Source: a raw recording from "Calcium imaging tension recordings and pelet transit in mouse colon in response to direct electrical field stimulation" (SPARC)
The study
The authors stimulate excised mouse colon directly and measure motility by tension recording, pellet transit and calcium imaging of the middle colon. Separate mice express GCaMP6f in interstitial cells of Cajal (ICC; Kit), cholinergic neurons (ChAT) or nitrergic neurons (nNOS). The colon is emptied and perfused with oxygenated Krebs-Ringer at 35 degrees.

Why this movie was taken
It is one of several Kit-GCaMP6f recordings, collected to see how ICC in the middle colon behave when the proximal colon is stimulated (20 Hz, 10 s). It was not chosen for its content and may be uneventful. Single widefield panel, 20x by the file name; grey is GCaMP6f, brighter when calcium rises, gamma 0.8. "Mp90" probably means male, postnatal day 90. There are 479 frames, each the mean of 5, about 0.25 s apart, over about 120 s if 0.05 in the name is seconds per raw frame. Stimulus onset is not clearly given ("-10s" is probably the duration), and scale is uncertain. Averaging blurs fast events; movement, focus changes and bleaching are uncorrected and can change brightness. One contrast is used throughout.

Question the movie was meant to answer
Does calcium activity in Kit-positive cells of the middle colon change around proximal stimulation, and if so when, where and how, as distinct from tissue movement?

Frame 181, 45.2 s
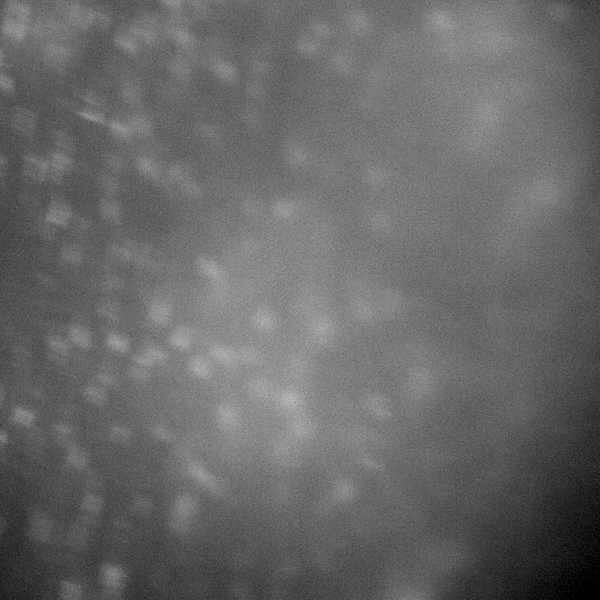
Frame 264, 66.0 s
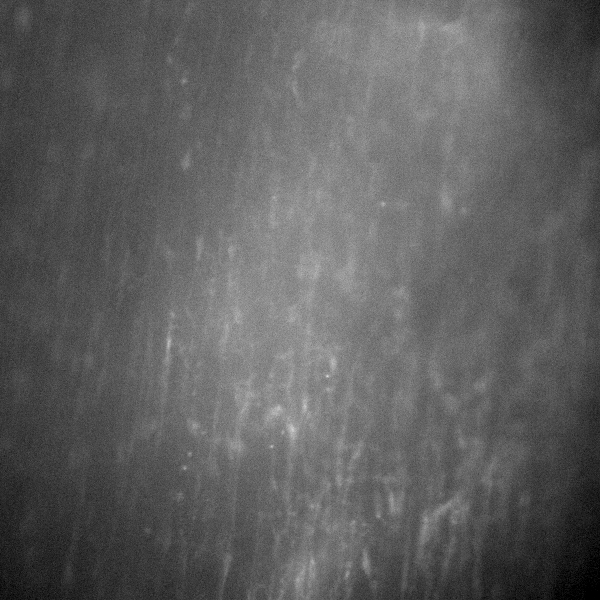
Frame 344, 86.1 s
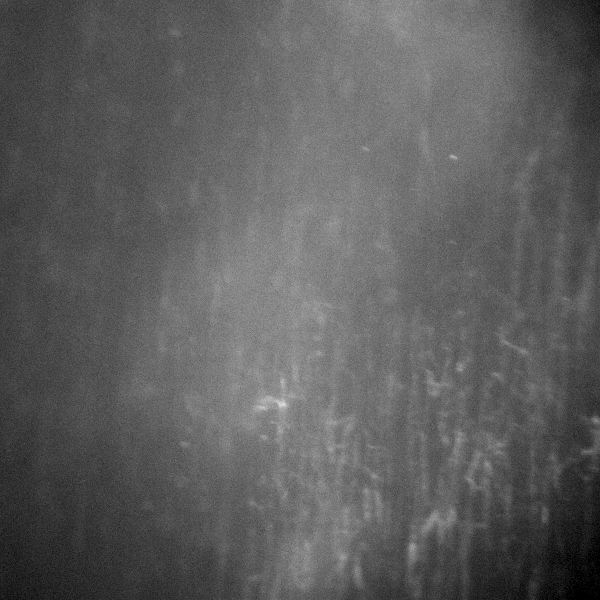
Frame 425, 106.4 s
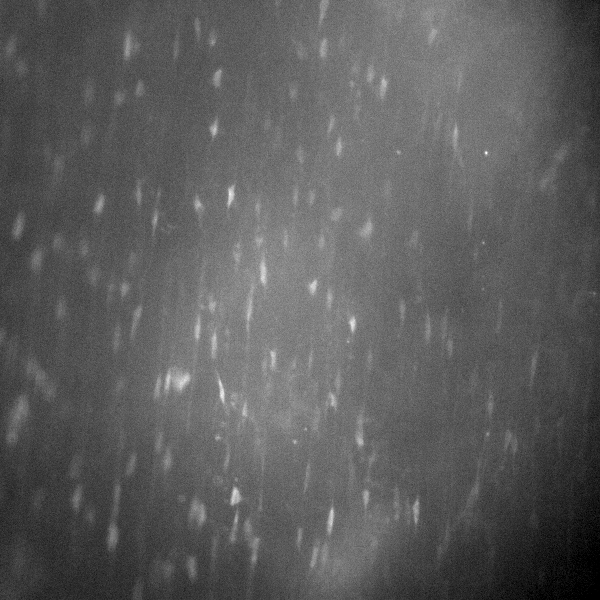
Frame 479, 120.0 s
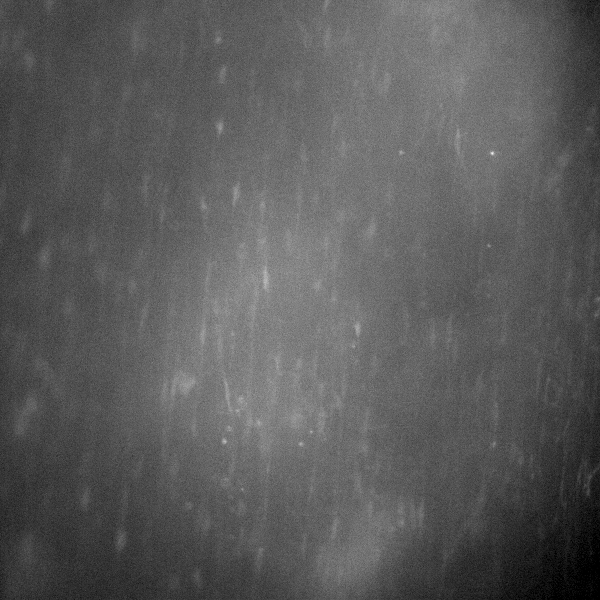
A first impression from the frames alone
ICC pacemaker quickens after the strong contraction and only slowly returns. Seen: waves come about every 5 s until 27 s, then after gaps of 6.2, 5.2, 4.1 and 4.9 s. The shortest gap is 3.5 s (47-51 s). Gaps stay near 3.9 s until about 82 s and lengthen to about 4.3-4.5 s by the end. The kymograph shows the same closer spacing. Brightening alternates with silence across the field, so movement alone cannot set the rhythm. Inference: a 10 s stimulus at about 30 s (onset taken from a matching published protocol, not marked in this file) leaves a frequency increase lasting over a minute. My earlier summary notes that three sibling ICC recordings also quicken. A slow transmitter or second messenger, rebound from nitrergic inhibition, stretch, or a change of pacemaker could cause it.

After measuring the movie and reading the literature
Gut pacemaker runs faster after a stimulated contraction
In 4 of 4 recordings of mouse colon, calcium waves in the gut's pacemaker cells ran about 26-32% faster after an electrically evoked contraction and were still 5-18% above their starting rate when filming ended; no unstimulated recordings were available, and the cause is untested.

Three deciding tests are missing: unstimulated films, motion-registered traces, and any drug or paralysed control. What follows is a firm change in rhythm with an untested cause.

Before stimulation, calcium waves cross the Kit-positive network of the middle colon about every 5 s, separated by silent gaps. After the evoked contraction they come about every 3.9 s, then slow to about 4.3 s without regaining 5 s. The first reader's timings are confirmed, in 36 tiles and by autocorrelation. Blur makes 38-48 s uncertain, so the single 3.5 s gap should not be stressed. Averaging five raw frames limits precision to about 0.25 s but cannot create the change.

It repeats in 4 of 4 stimulated ICC films: rate gains of 26-32% at the fastest and 5-18% at the end. The largest figure comes from a poorly measured stretch of 22_0516; its cleaner later value is still 19% up. Recovery is not smooth: two films shorten slightly again near the end. Waves do not narrow at 60-80 s; the quiet gap shortens.

A matching paper gives stimulation 30 s into 2-min, 20 frames/s videos. Neurons in 2 of 2 sister films brighten at frames 119-127, which is 30-32 s at that rate but about 35-38 s if 0.06 in their names is seconds per frame. Sustained quickening begins at about 47-52 s, though some intervals shorten from about 37-42 s and one long interval interrupts in 3 of 4. An early lengthening that could mean inhibition is present in only 2 of 4.

A slow neural after-effect is my favourite cause (about 45%). Stretch or tone is next (about 25%): contraction and nerve activity are never separated here. A change of pacemaker (about 20%) is suggested by flattened wave direction in 22_0518, where the reversed fits are poor, but 2 of 3 readable films keep their direction. Time or light is unlikely alone, yet two baselines already shorten, so part of the late residue could be drift. The same cells were verified before and late, not at the peak.

The apparent source paper reports only the resting ICC rhythm in the passages I read. The nearest paper opened, on rat distal colon, shows faster contractions after neurogenic inhibition. New here is the rate rise in the ICC waves themselves, lasting to the end of filming. Larger ripples after rat colonic contractions and post-stimulus ICC excitation in small intestine are also known. A 2022 PNAS paper on colonic ICC could not be opened. I class this as a new case of a known kind.

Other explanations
1. Stretch, shape change or tone after contraction (about 25%; never separable here, since nerve activity and contraction always occur together). For: the period falls with the displacement in 4 of 4, and the latest minimum is in the film with the longest disturbance (22_0516). Against: late views match early ones in 4 of 4, with only a 5-px shift in main, while intervals are still short; but shifts of 15-56 px remain in the other three, so tissue had not fully returned there.

2. A different pacemaker site or layer takes over (about 20%). For: in 22_0518 the right-to-left gradient falls from about -0.5 s/100 px to near zero with nominal reversal, then returns; the reversed fits are poor (r2 0.13-0.46). In main it falls from -0.45 to -0.05; focus shifts. Against: 2 of 3 readable films (main, 22_0517) keep right-to-left travel when fastest (about -0.2 s/100 px). Gradients for 22_0516 were cut off in the output and not read. A moving source could shift a few intervals, not 15 waves.

3. Time, light or warming (about 8%). Baseline slopes are -0.026 (p 0.02), -0.021, +0.011 and -0.003 s/s, and the change is a drop with partial recovery. But 2 of 4 baselines already shorten, and these are the two whose late intervals shorten again, so their late residue could be drift. No sham film tests this.

4. Missed waves, focus or motion artefact (under 3% as the whole cause). Unsupported outside about 38-48 s (70-85 s in 22_0516): flat quiet gaps, tile agreement, autocorrelation.

5. Direct electrical pacing by the electrodes: unlikely, since the fast rhythm outlasts a 10 s train.

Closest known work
NEAREST OPENED: PMC7891183 (passages): rat distal colon strips; xenin-25 causes neurogenic inhibition followed by contractions at higher frequency, TTX- and ODQ-sensitive, attributed by its authors to offset of nitrergic neurons via ICC. Same: raised rhythm rate after neural activation. Left as new here: it is seen in the ICC calcium waves themselves, in mouse middle colon at 12-17/min, after proximal electrical stimulation, and lasts to the end of filming. Theirs was a drug stimulus, tension, about 0.6/min.

PMC11937701 (opened, passages): same preparation and stimulus; ICC at rest only in what I read.

PMC3618275 (opened, passages): rat colon, long-distance contractions always followed by 30-60 s of larger ripples (slow-wave-rate contractions ascribed to submuscular ICC). Different: amplitude, proximal colon; frequency described as quite constant.

PMC5889480 (opened, passages): mouse small-intestine ICC-DMP, EFS suppresses, then post-stimulus Ca2+ firing rises via muscarinic and NK1 receptors. Different: stochastic cells, 5 s window.

PMC6416298 (opened, passages): TTX/L-NNA/ODQ raise Ca2+ firing in proximal-colon intramuscular ICC.

PMC7806270 (opened, passages): mouse colon ICC-SM pacemaker, about 15 cpm; no post-EFS rate found.

Koh et al. 2022 PNAS (title in a reference list; not opened, id tried not in the open collection): post-stimulus responses originating in colonic ICC. It may report something close, so novelty is provisional.

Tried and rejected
Missed or doubled waves: flat quiet gaps, ratio not 2:1. Brightness/focus artefact: autocorrelation agrees outside the contraction; high-pass agrees in main but lost waves in 22_0518 and 22_0516. Monotonic drift as the whole cause: drop then partial recovery, slopes differ in sign. Direction reversal as a necessary cause: 2 of 3 readable films keep direction. Narrower waves as the cause: at 60-80 s centre FWHM is no smaller than baseline in 4 of 4 (1.76 to 1.81, 1.66 to 1.91, 1.55 to 1.61, 1.76 to 1.86 s); later dips below baseline (to 1.61-1.69 s in main and 22_0516) are under one 0.25 s frame. Contraction rate from motion in neuron movies failed and is not used.

